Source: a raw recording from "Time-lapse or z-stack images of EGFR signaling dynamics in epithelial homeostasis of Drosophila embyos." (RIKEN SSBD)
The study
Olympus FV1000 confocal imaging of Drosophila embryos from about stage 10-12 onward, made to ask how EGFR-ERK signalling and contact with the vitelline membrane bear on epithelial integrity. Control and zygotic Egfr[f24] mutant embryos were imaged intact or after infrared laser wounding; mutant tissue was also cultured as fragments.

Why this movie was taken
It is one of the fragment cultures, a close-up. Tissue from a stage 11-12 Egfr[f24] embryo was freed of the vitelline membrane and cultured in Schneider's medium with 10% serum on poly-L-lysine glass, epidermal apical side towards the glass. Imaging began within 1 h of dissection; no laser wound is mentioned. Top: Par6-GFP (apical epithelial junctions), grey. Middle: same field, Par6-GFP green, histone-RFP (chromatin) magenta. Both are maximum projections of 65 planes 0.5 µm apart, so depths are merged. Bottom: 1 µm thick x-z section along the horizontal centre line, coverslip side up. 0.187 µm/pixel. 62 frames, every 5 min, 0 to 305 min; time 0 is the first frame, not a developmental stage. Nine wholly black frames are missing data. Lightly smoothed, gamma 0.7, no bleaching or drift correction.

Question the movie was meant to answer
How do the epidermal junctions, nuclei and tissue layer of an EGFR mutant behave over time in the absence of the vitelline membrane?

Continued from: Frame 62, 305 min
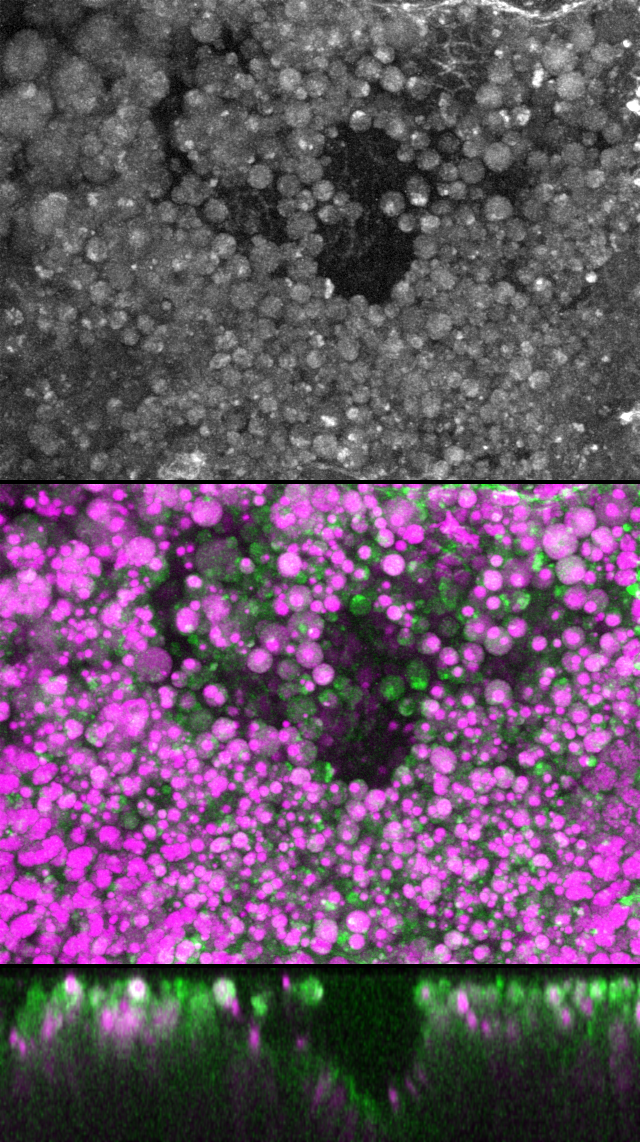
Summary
The embryonic epidermis is a polarised sheet held together by Par6-marked apical junctions. Here, without EGFR function or the vitelline membrane, it first stays joined: at 0 min a nearly continuous mosaic covers domes and furrows. Cells finish a round of mitosis over the first 40 min, while one Par6-rich patch forms a hollow, probably a tracheal pit. From about 75 min the tissue divides into coherent domes and clusters of rounded cells with diffuse Par6 and compact chromatin, probably dying. A second cluster forms by 100 min, and round cells appear outside the Par6-lined surface, suggesting extrusion. A much larger mass of loose cells enters from the field edges, so local shedding does not explain them all. In another mutant fragment from this dataset the sheet itself turns into loose cells, spreading from its ends, with almost no mosaic left by 160 min; the mass here may likewise be epithelium that broke up out of view.

From about 115 to 165 min the surviving sheet sinks from about 7 to 24 µm below the top of the section while loose cells stay at the glass, so it is probably contracting or curling. Its middle cluster disperses by 195 min. The remaining mosaic folds into a trough by 235 min, and loose cells close over its flank until about 285 min. At 305 min faint outlines persist in the fold and clearer ones in a small outer dome.

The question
The movie answers this partly. The junctions are not lost everywhere at once: closed Par6 mosaics persist at 160 and 235 min, and a few outlines remain at 305 min. Nuclei first include many mitotic figures (0-20 min); later those in the domes stay ordinary, while compact chromatin balls multiply and dominate the rounded cells (75-305 min). The layer goes from nearly continuous (0 min) to a sunken, folded remnant (160-305 min sections). Removing the membrane therefore did not keep this mutant sheet intact and spread. Depth, lateral sliding and covering cells obscure how much epithelium was truly lost; focus drift and bleaching do not explain it, because cells at the glass keep their depth and brightness. Without control fragments or intact mutants alongside, neither EGFR loss, lost confinement nor dissection can be assigned as the cause.

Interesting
1. Two clusters of rounded cells arise near Par6-rich invaginations, about 45 µm or one segment apart. Pit cells may be especially vulnerable, or bending may strain them, or corpses may simply collect there, since EGFR loss raises hid in most epidermal cells (PMC6231689). Confidence is low, with only two sites. Test with a tracheal marker, a live caspase reporter and blocked apoptosis, against control fragments.

2. Surviving cells keep connected junctions while the sheet withdraws nearly 20 µm from the glass and folds. Retained junctions could transmit actomyosin tension that curls an unanchored sheet. Withdrawal is fairly certain; its cause is not. Test with myosin imaging, laser cuts and Rho-kinase inhibition.

3. Some loose cells contain several chromatin bodies, and one moved about 13 µm while changing shape between 135 and 160 min, outpacing its neighbours. They may be haemocytes clearing corpses. The mass closing over the fold moves together at about 0.3 µm per minute, more like a displaced sheet than independently migrating cells. Confidence is moderate for that cell, low for the mass. Test with a haemocyte marker, an acidification reporter and haemocyte ablation.

4. The hollow forms while cells divide, with condensed figures at its mouth. Mitosis can drive tracheal invagination in other embryos (PMC6707767), so it might substitute for EGFR here. Confidence is low. Test with a tracheal marker and a block of the last division.

